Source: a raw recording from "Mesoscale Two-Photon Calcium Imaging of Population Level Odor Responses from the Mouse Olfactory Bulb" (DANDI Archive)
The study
The authors image the glomerular layer on the dorsal surface of both olfactory bulbs in awake, head-fixed mice on a running wheel, through a chronic cranial window, to ask how odours are represented across the population of glomeruli, during an odour and after it ends.

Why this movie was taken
It is one trial of many in a block protocol in which four odours were each given 10 times for 5 s, with 55 s between trials; nobody chose it for what it shows. The male Thy1-GCaMP6f mouse receives methyl salicylate (presentation no. 5) from 9.8 to 14.8 s; recorded wheel speed is 0.0 throughout. GCaMP6f brightens as calcium rises. Top: fluorescence. Bottom: change from the mean before the odour (dark grey none, white a rise, black a fall; -36% to +118%). Three two-photon mesoscope strips are stitched; black margins were not scanned. Pixels are 5 µm. The clip has 144 frames, about 0.42 s apart, over 59.66 s; each averages 6 raw frames, so faster events are blurred. Both panels are smoothed, dim pixels are damped in the lower one, and motion and bleaching are uncorrected. The view may be rotated or mirrored.

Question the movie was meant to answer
Does fluorescence change around the odour presentation, and if so where, in which direction and for how long?

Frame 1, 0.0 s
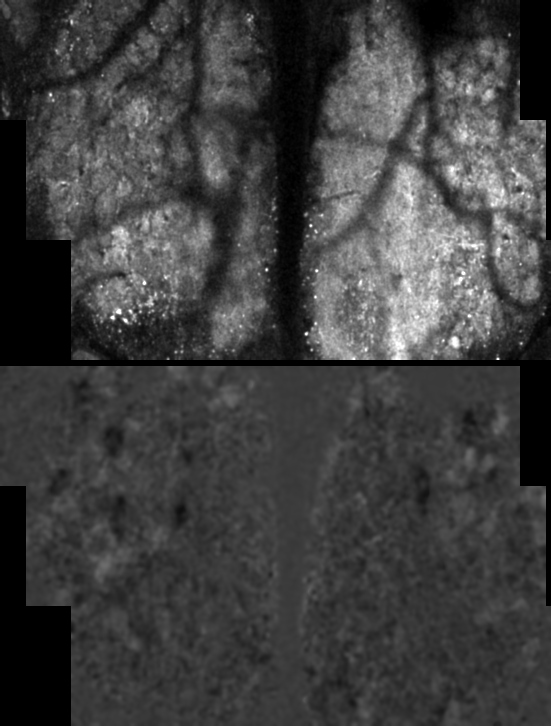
The two olfactory bulbs lie either side of the dark midline cleft, and surface blood vessels shadow the tissue as dark branching bands. In Thy1-GCaMP6f mice the reporter is expressed mainly in mitral and tufted cells, the bulb's output neurons, so the signal here probably comes largely from their dendritic tufts packed into glomeruli. In the mouse, sensory neurons carrying the same odorant receptor converge on a few glomeruli and release glutamate onto those tufts. Local interneurons then restrain both the sensory terminals and the output cells. An odour can therefore excite some glomeruli and suppress others, and either effect may outlast the stimulus.

Methyl salicylate will test which dorsal glomeruli respond, in which direction and for how long. It is still almost 10 s away, so the bulbs are now in their resting state, driven by breathing, background air and ongoing circuit activity. That activity is not perfectly even: a few glomerulus-sized patches sit below their pre-odour mean and others slightly above it, in both bulbs, most clearly in the lateral part of each. These probably reflect spontaneous calcium fluctuations. The thin pale rim along the midline edge is more likely slight brain movement than neural activity.

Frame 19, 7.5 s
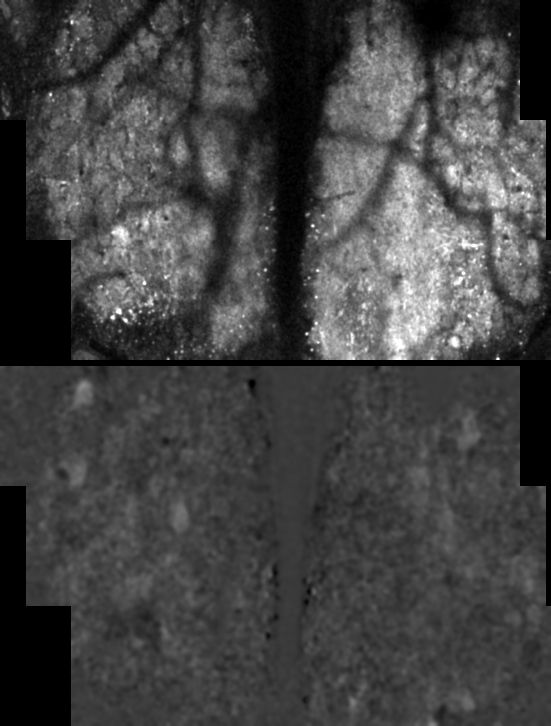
The output-cell tufts are fluctuating on their own before any odour arrives, and the swings are largely shared between the bulbs. Lateral glomeruli of both rise at 2.5, 3.3 and 4.6 to 5.0 s and fall about 8 to 9% below their mean at 6.3 s. They then jump to their largest peak so far, about 6 to 10% above it, at 7.1 s; by 7.5 s roughly half of that remains. The medial parts change far less. Individual glomeruli also follow their own course: an oval one beside a large vessel in the dimmer bulb stays low at 2.5 s while its neighbours rise. It then joins the later swings and is now above its mean, and brighter in the raw fluorescence too.

In other awake mice, sniffing synchronises output-cell activity across the bulb even without odour (PMC3610170), so a shared sniff drive is the likeliest cause, perhaps with arousal. Local excitation and inhibition could add the differences between glomeruli. The wheel is still, so running is not the cause. Dark midline edges at 7.1 and 7.5 s show that slight brain movement accompanies the largest swing. A convincing odour response must therefore outlast or exceed these second-scale swings.

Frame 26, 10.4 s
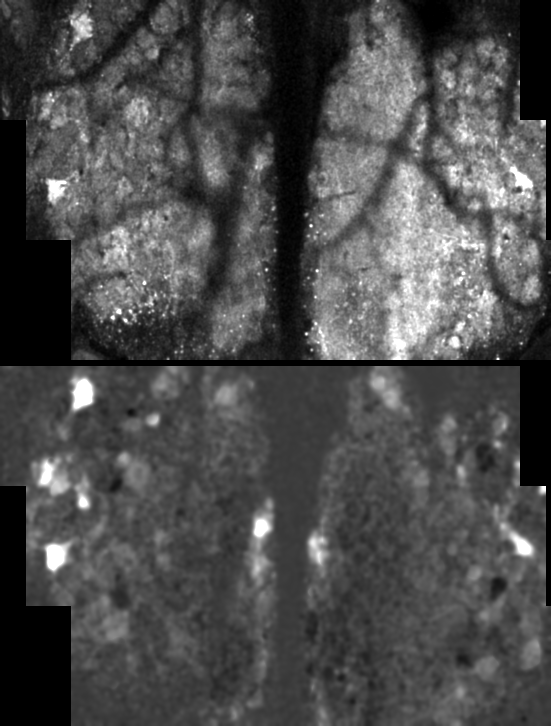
Methyl salicylate has begun to drive the output-cell tufts, and the response is sparse, bilateral and mixed in sign. Before onset both bulbs were still swinging together, dipping at 8.3 s and rising laterally at 9.2 s. By 10.0 s a few discrete glomeruli are rising, including one on each bulb facing the midline at roughly mirrored positions, perhaps glomeruli of the same receptor. By 10.4 s several lateral patches, barely raised or near baseline one frame earlier, have become the strongest responders and are obvious in raw fluorescence, so recruitment is staggered. Differences in receptor affinity and local circuitry could explain this.

A few patches fall as others rise. The oval glomerulus beside the large vessel dips at 10.0 s and is back near its mean by 10.4 s, while one in the lateral part of the other bulb stays low. Interneuron inhibition probably contributes, though a spontaneous dip cannot be excluded. The strong rises clearly exceed earlier fluctuations; the fainter midline rim may still include movement.

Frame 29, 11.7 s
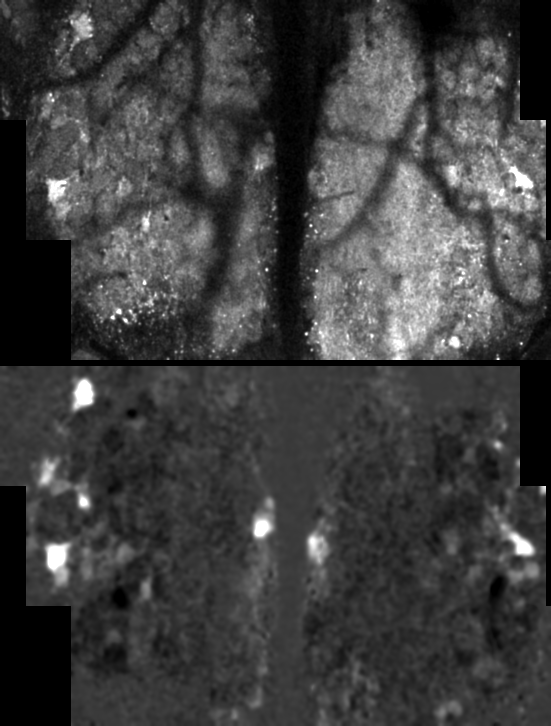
The output-cell response has narrowed: the strongest glomeruli hold their calcium high while weaker activity around them falls away. The mirrored midline pair and the brightest lateral glomeruli of both bulbs stay about 40 to 105% above baseline in raw fluorescence. They show no shared, steady decline, so clipping at white in the change panel is not hiding strong adaptation. GCaMP6f fluorescence halves within a few tenths of a second (about 0.14 s in one Thy1 line, PMC4177405), so they are probably still being driven. One cluster in the dimmer bulb's lateral part has weakened.

Many faintly raised lateral glomeruli dim at 10.8 s, partly return at 11.3 s, then reach or fall below baseline by 11.7 s. Two lateral patches, one per bulb at loosely mirrored positions, are now clearly suppressed, by about a third. Both dropped in the first odour view at 10.0 s and have been below baseline in every view since, which fits an effect of the odour better than the brief pre-odour dips. Lateral inhibition through periglomerular and short-axon cells could cause it. In other mice, however, suppressed output-cell calcium nearly always came with reduced glutamate input (PMC8059884), so weaker receptor-neuron drive is a serious alternative. A few small patches beside strong responders are newly raised, perhaps slower or weaker inputs.

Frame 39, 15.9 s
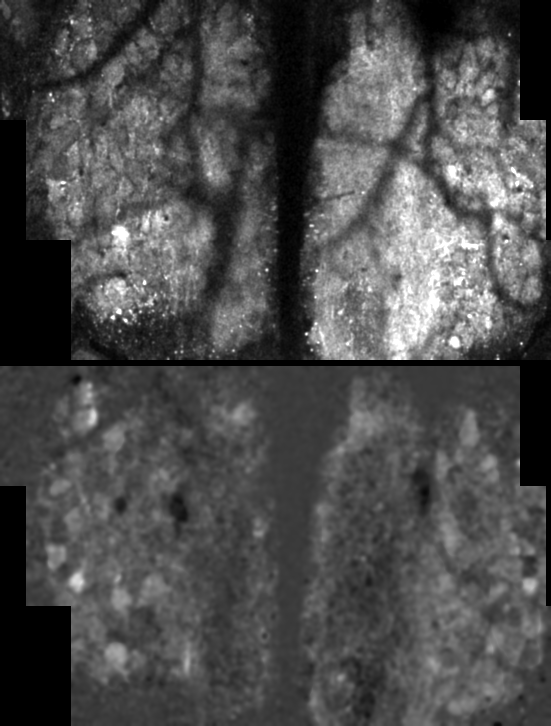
Once methyl salicylate ends at 14.8 s, the output-cell tufts lose their sustained excitation, the suppressed glomeruli rebound, and a broad rise follows. The strongest lateral glomeruli and the midline pair stay high until the odour ends, while a weaker lateral cluster in the dimmer bulb fades gradually, perhaps through adaptation. By 15.4 s the strong responders are down to roughly a quarter to a third of their plateau. A fall this fast fits loss of receptor drive followed by GCaMP6f decay, with little excitatory afterglow.

At least five glomeruli, spread over both bulbs, have stayed below baseline in every view from 10.0 to 15.0 s. The two clearest then flip within one view, from at least a third below baseline to about 20% above it at 15.4 s, and are higher still at 15.9 s. This locking to both onset and offset is strong evidence for odour-driven suppression, with rebound on release.

By 15.9 s unexcited lateral tissue has also risen, by 12 to 19%, above any pre-odour swing. A sniff or arousal change could supply that shared drive. The two flips came first, before the medial edge of the brighter bulb paled, so the movement that may inflate the broad rise does not explain them. A patch beside a large vessel in each bulb turns low from 15.4 s.

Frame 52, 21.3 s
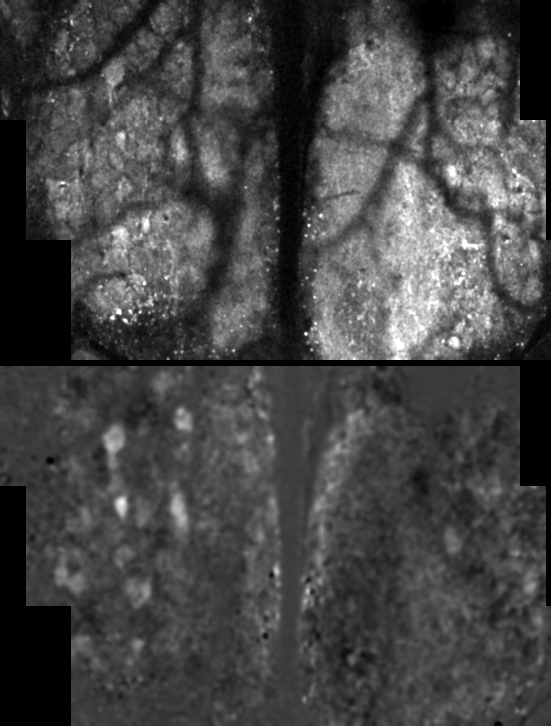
The output-cell tufts stay in a raised state that grows after the odour, with selective alternation inside it. The rise spreads from lateral glomeruli to medial tissue of both bulbs and peaks near 19.2 s, about 15 to 20% above baseline. It dips to about 8% at 20.4 s, leaving patchy lows, recovers at 20.9 s and is nearly gone at 21.3 s. This exceeds every pre-odour swing in size and duration. The midline rim pales in step up to 19 s, so a shift of the brain or focus may contribute much of the slow component; sniffing or arousal could supply the rest.

The oval glomerulus beside the large vessel in the dimmer bulb, and a smaller neighbour, stay low through 17.9 s. Both jump above baseline at 18.4 s. The oval reaches nearly 80% at 19.6 s, more than double its pre-odour peak, falls to about 25% at 20.4 s and rises again with its neighbour by 21.3 s. Inhibition that outlasts methyl salicylate, followed by rebound, could explain this. However, the oval also swung from low to high before the odour, so spontaneous alternation remains an alternative. A roughly mirrored vessel-side patch in the brighter bulb is also low until about 17.9 s and recovers weakly, but dips again at 20.4 s.

One raised lateral glomerulus fades only after 17.5 s, so decay is uneven.

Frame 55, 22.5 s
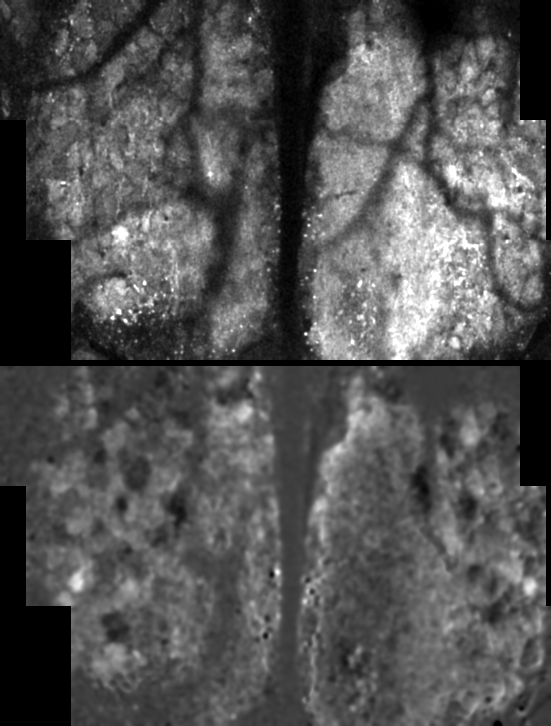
The output-cell tufts invert their pattern within about a second, although methyl salicylate ended almost 8 s ago. The oval glomerulus in the dimmer bulb fades from 21.7 s, is near baseline by 22.1 s and is below it at 22.5 s; the core of its smaller neighbour falls low against its surroundings too. Meanwhile many lateral glomeruli around them rise, the lateral part of the brighter bulb brightens, and medial tissue of both bulbs rises as well, to about 15 to 20%. The brighter bulb's vessel-side patch is deepest at 22.1 s and still low, and other discrete patches in both bulbs go low.

This closely resembles the pattern at 15.9 s, so part of that off-response may be a recurring circuit state rather than wholly a consequence of odour offset. A change in sniffing or arousal could excite many glomeruli and recruit interneurons that inhibit this subset; none of these is measured here. The oval's alternation resembles its pre-odour swings in kind but is more than twice as large, so an odour after-effect acting on an intrinsic alternation remains possible. The paler medial rim and outlined edges in the brighter bulb suggest that movement adds to the diffuse rise, but hardly explains opposite changes in neighbouring glomeruli.

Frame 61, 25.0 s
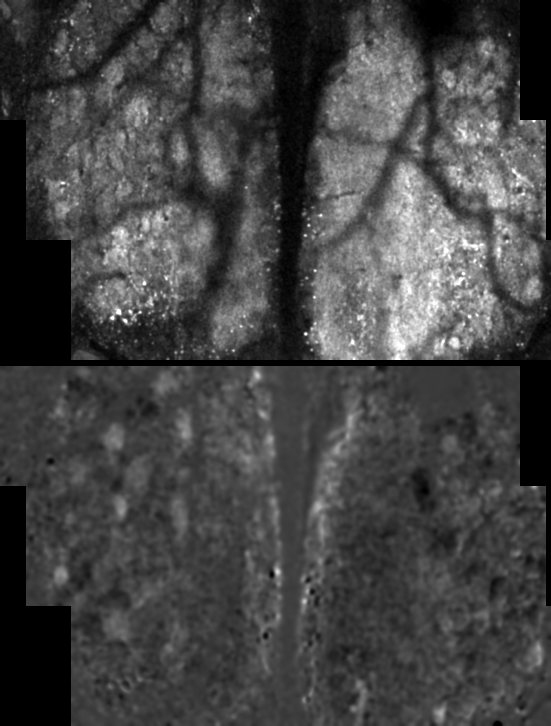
The output-cell tufts leave the broadly raised state, and the selective low phase reverses first. In the dimmer bulb, the oval glomerulus and its smaller neighbour recover by 23.4 s, then rise with several other discrete glomeruli at 23.8 and 24.2 s, the oval to about 60%. Both drop to about 20 to 25% by 24.6 s and are no higher at 25.0 s, when they stand out mainly because the tissue around them has dimmed. A larger neighbour that was also low at 22.5 s is only faintly raised by 25.0 s, so glomeruli leave suppression at different speeds. Some of the raised glomeruli had not been suppressed, so rebound alone cannot explain the set. Intermittent input, perhaps linked to sniffing, may add to release from inhibition.

The broad rise holds at about 15 to 19% in lateral parts of both bulbs, and as much medially, until 24.2 s, then sinks to near baseline laterally by 25.0 s. The elevation that began just after methyl salicylate has thus lasted about 9 s, interrupted by brief dips. The midline rim is still pale at 25.0 s, so displacement alone does not set the level. The brighter bulb's vessel-side patch recovers by 23.4 s, rises only briefly at 24.2 s and dips again at 25.0 s, which weakens its pairing with the oval. Fast reversals this late favour ongoing circuit dynamics riding on the slow elevation.

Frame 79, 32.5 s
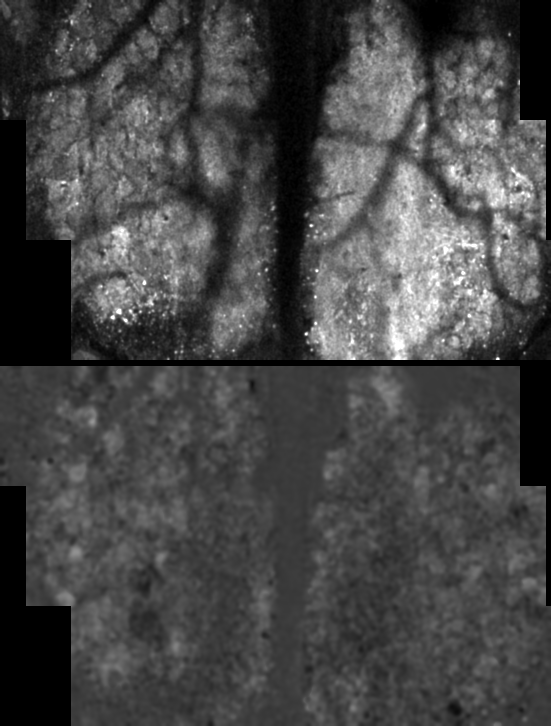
The output-cell tufts pass through a quiet phase and then a series of brief shared lateral rises, about 14 to 18 s after methyl salicylate ended. Most of the discrete glomeruli raised at 25.0 s in the dimmer bulb fade by 26.3 s, while lateral patches in the brighter bulb stay low. Both bulbs are near baseline at 27.5 s. Lateral glomeruli in both rise to about 11% at 28.4 s, and remnants linger at 28.8 s. A rise at 29.6 s leaves weak activity at 30.0 s, mainly in the dimmer bulb; a broader bilateral one follows at 30.9 to 31.3 s. That one has collapsed to baseline by 31.7 s, and another is under way at 32.5 s, with two low patches among the raised glomeruli of the dimmer bulb.

Such repeated bilateral rises resemble the pre-odour swings in size and fit a shared sniffing or arousal drive better than a lingering odour trace. The oval glomerulus no longer alternates clearly. The far-lateral glomerulus of the dimmer bulb that responded most strongly to methyl salicylate is now mildly low from 30.0 to 32.1 s, about as low as before the odour in its first few seconds.

The bright midline rim and paired specks largely disappear by 31.3 s, which supports movement as their source.

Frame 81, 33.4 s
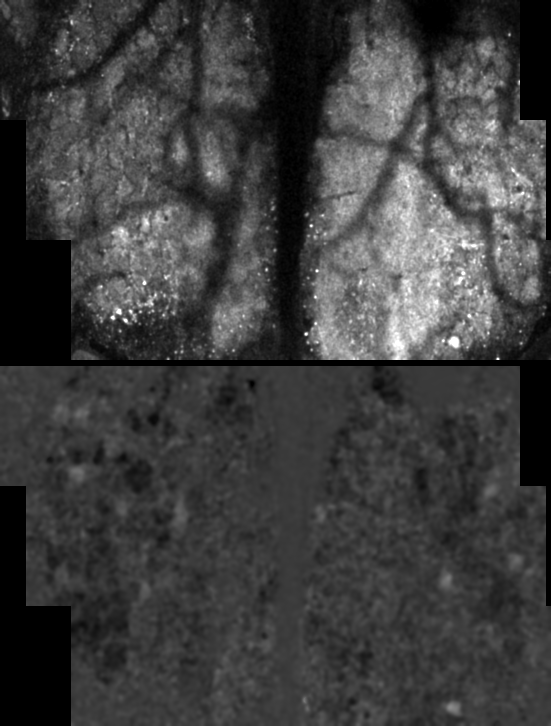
The output-cell tufts drop abruptly out of a shared lateral rise, about 18 s after methyl salicylate ended. The rise is undiminished at 33.0 s, at about 7 to 9% in both bulbs. By 33.4 s many lateral glomeruli in both are below baseline, most strongly in the dimmer bulb, while the two patches that had stayed low among them return to near baseline. The vessel-side oval glomerulus does not fall with them: it was mildly raised during the shared rise and still is, so it now stands out against dim neighbours without having switched on. In the brighter bulb, a vessel-side patch dips first, at 33.0 s, and a few small lateral glomeruli are raised as others fall.

A fall within about 0.4 s fits sudden loss of a common drive, perhaps a pause in sniffing. Release from inhibition could hold up the few glomeruli that resist it, but a separate input to them would look the same. One small spot in the brighter bulb goes from low to bright by 33.0 s, and the midline rim fades by 33.4 s, so a slight focus shift may add to these changes.

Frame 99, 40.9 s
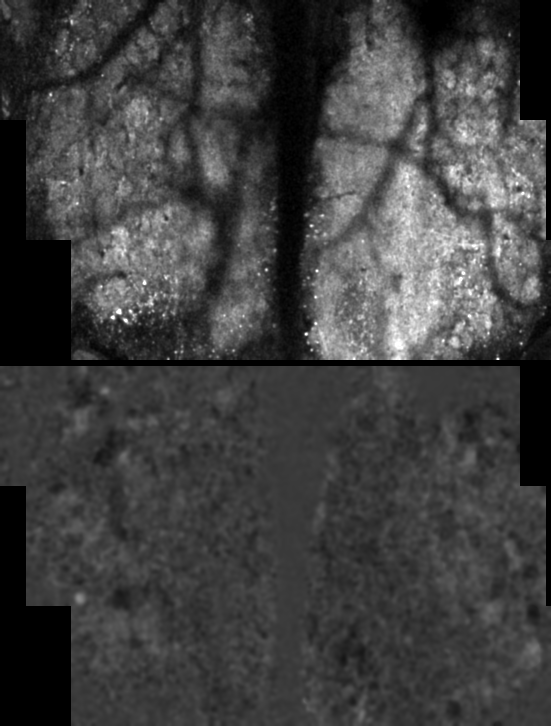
The output-cell tufts keep making brief shared swings around weaker, patchier activity, 20 to 26 s after methyl salicylate ended. Lateral glomeruli in both bulbs rise weakly at 34.6 s and are broadly below baseline by 35.9 s, leaving one patch raised among them. A clearer bilateral rise, about 5%, follows at 36.7 s and is gone by 37.1 s. Another dip at 39.2 s gives way to a faint, uneven lateral rise from 39.6 s. Such repetition favours a fluctuating common drive, perhaps sniffing or arousal, over a lingering odour response.

The oval glomerulus fades by 34.6 s and dips with its neighbours at 35.9 s, so it does not reliably oppose them. Meanwhile a discrete far-lateral patch in each bulb is clearly low at 38.4 and 39.6 s and partly recovers by 40.9 s. The one in the dimmer bulb is the glomerulus that methyl salicylate had excited most, whereas the one in the brighter bulb was not excited, so the two are unlikely to be a pair sharing odour tuning. A slow after-depression of the strongest responder is possible, but it was above baseline at 34.6 s and had also been low in the first seconds of the trial. Midline specks at 34.6, 35.9 and 39.6 s show that movement still contributes.

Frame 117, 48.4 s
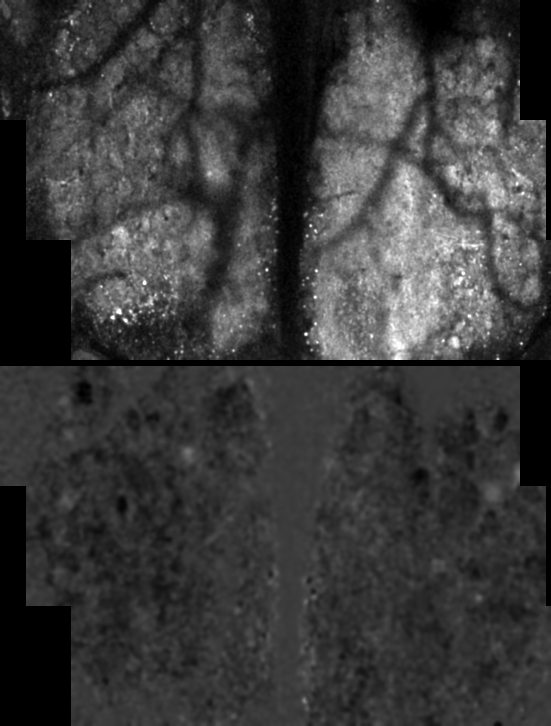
The output-cell tufts make several more shared swings and then enter a low state broader than earlier dips, 28 to 34 s after methyl salicylate ended. Lateral glomeruli of both bulbs rise at 41.3, 42.6 and 43.4 s, with falls below baseline between these peaks, and are low again at 44.2 to 44.6 s. From 45.5 to 46.3 s a few lateral glomeruli in each bulb brighten, at 45.9 s against a dim surround; they are gone by 47.1 s, when both bulbs are widely low. The low state persists at 48.4 s and includes medial tissue. Waning sniff or arousal drive could explain the falls; bleaching or focus drift may deepen the late low level.

A patch in the dimmer bulb, beyond a large vessel, is low in every view from 43.4 to 48.4 s. It is the glomerulus that methyl salicylate excited most, so its low level is a different matter from the suppression of other glomeruli during the odour; it may be a slow after-depression. Part of it is relative, since it was also mostly low in the first 6 s and its baseline includes a burst at 7.1 s. Another patch, low amid the 43.4 s rise and lower at 47.1 s, is the dimmer bulb's most clearly odour-suppressed glomerulus. It can therefore dip without odour too, but less steadily than during the stimulus.

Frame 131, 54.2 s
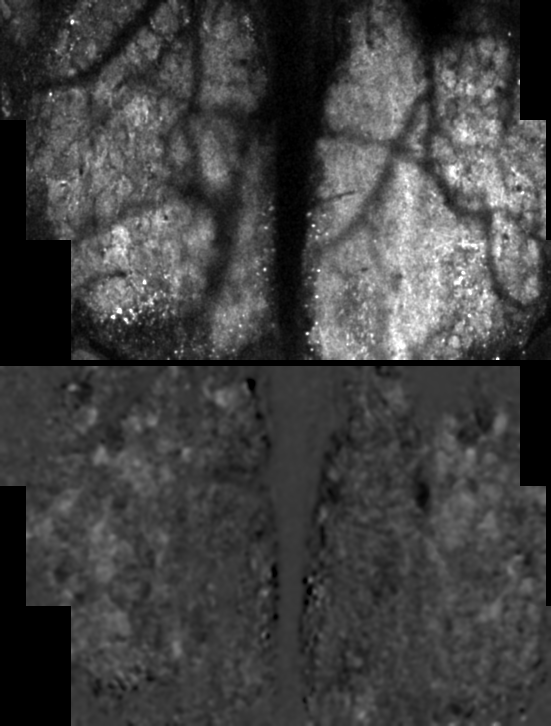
The output-cell tufts leave the broad low state and swing repeatedly between low and raised, 34 to 39 s after methyl salicylate ended. Lateral glomeruli in both bulbs sink about 11% below baseline at 49.2 s, leaving one small raised patch per bulb at loosely mirrored positions. They are back at or slightly above baseline at 49.6 to 50.1 s, slightly low at 50.5 s, and low again in both bulbs at 51.3 and 51.7 s. They rise at 52.2 s, are low at 53.4 s and are most clearly raised at 54.2 s. Medial tissue changes much less.

Return above the pre-odour mean argues against bleaching as the main cause of the low state at 48.4 s, although these peaks are lower than the pre-odour ones, so a small downward drift is possible. A common drive that waxes and wanes within about a second, probably sniffing or arousal, fits better. Dark midline edges accompany the rises at 49.6, 52.2 and 54.2 s, so brain movement may inflate them or move together with that drive. The edges are just as dark at 53.8 s while the lateral glomeruli are still low, so movement alone does not set their level. The oval glomerulus dips with its neighbours at 51.3 and 53.4 s, further weakening the idea of a fixed opposing group.

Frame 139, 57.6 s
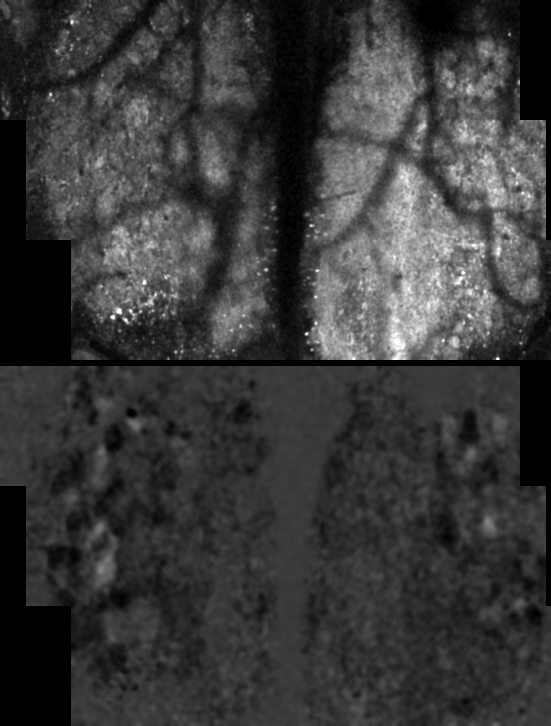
The output-cell tufts sink below baseline in both bulbs and break into a sharp mixed-sign pattern, some 43 s after methyl salicylate ended. The shared lateral rise falls away by 55.1 s, returns weakly at 55.5 s and is slightly below baseline by 55.9 s. At 56.3 and 56.7 s the average is near baseline, but several discrete glomeruli in each bulb are already deeply low at 56.7 s. At 57.2 s many lateral glomeruli are low. By 57.6 s a chain of glomeruli in the dimmer bulb's lateral part is clearly raised among deeply low neighbours, and the brighter bulb shows a smaller version, including one glomerulus already raised at 57.2 s.

Much the same pattern appeared at 45.9 s, and its raised set is not the one methyl salicylate excited. A recurring input, such as a sniff of the same background odour, could excite these glomeruli while interneurons suppress others, though sniffing is not measured. Dark midline edges at 55.5, 56.3 and 57.6 s keep movement as a confound for the average level, but it hardly explains opposite changes in neighbours. Intermingled excitation and suppression is therefore not unique to the odour; changes held in the same glomeruli through the stimulus are the stronger evidence.

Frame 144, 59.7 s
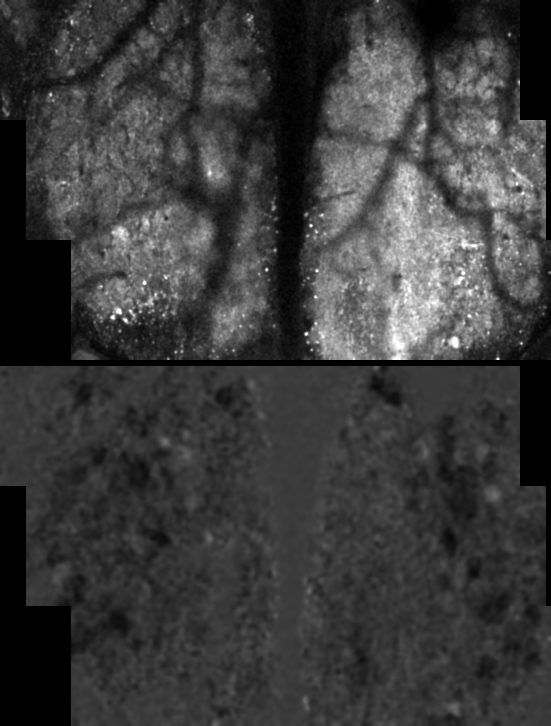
The output-cell tufts lose the sharp mixed pattern and end the trial in a mildly low, patchy state, about 45 s after methyl salicylate ended. By 58.0 s most of the deeply low lateral glomeruli in the dimmer bulb are back near or above baseline, while part of the raised chain lingers weakly until 58.4 s. Lateral tissue hovers around baseline at 58.0 and 58.8 s; by 59.7 s lateral glomeruli in both bulbs are again about 6% low. The dark midline edges come and go with the two higher views, so movement, perhaps breathing-linked, may inflate them. A vessel-side patch in the brighter bulb stays low at both 58.0 and 58.4 s.

Across this trial, the clearest odour response is sparse, bilateral excitation sustained through the stimulus and mostly lost within about 0.6 s of offset. A smaller set of glomeruli in both bulbs was held low from the first odour view to the last and then flipped above baseline, which is good evidence for odour-driven suppression with rebound. The broad elevation that followed for about 9 s exceeded any other swing, but brain displacement accompanied it, so its neural share remains uncertain; repeated trials would separate them.

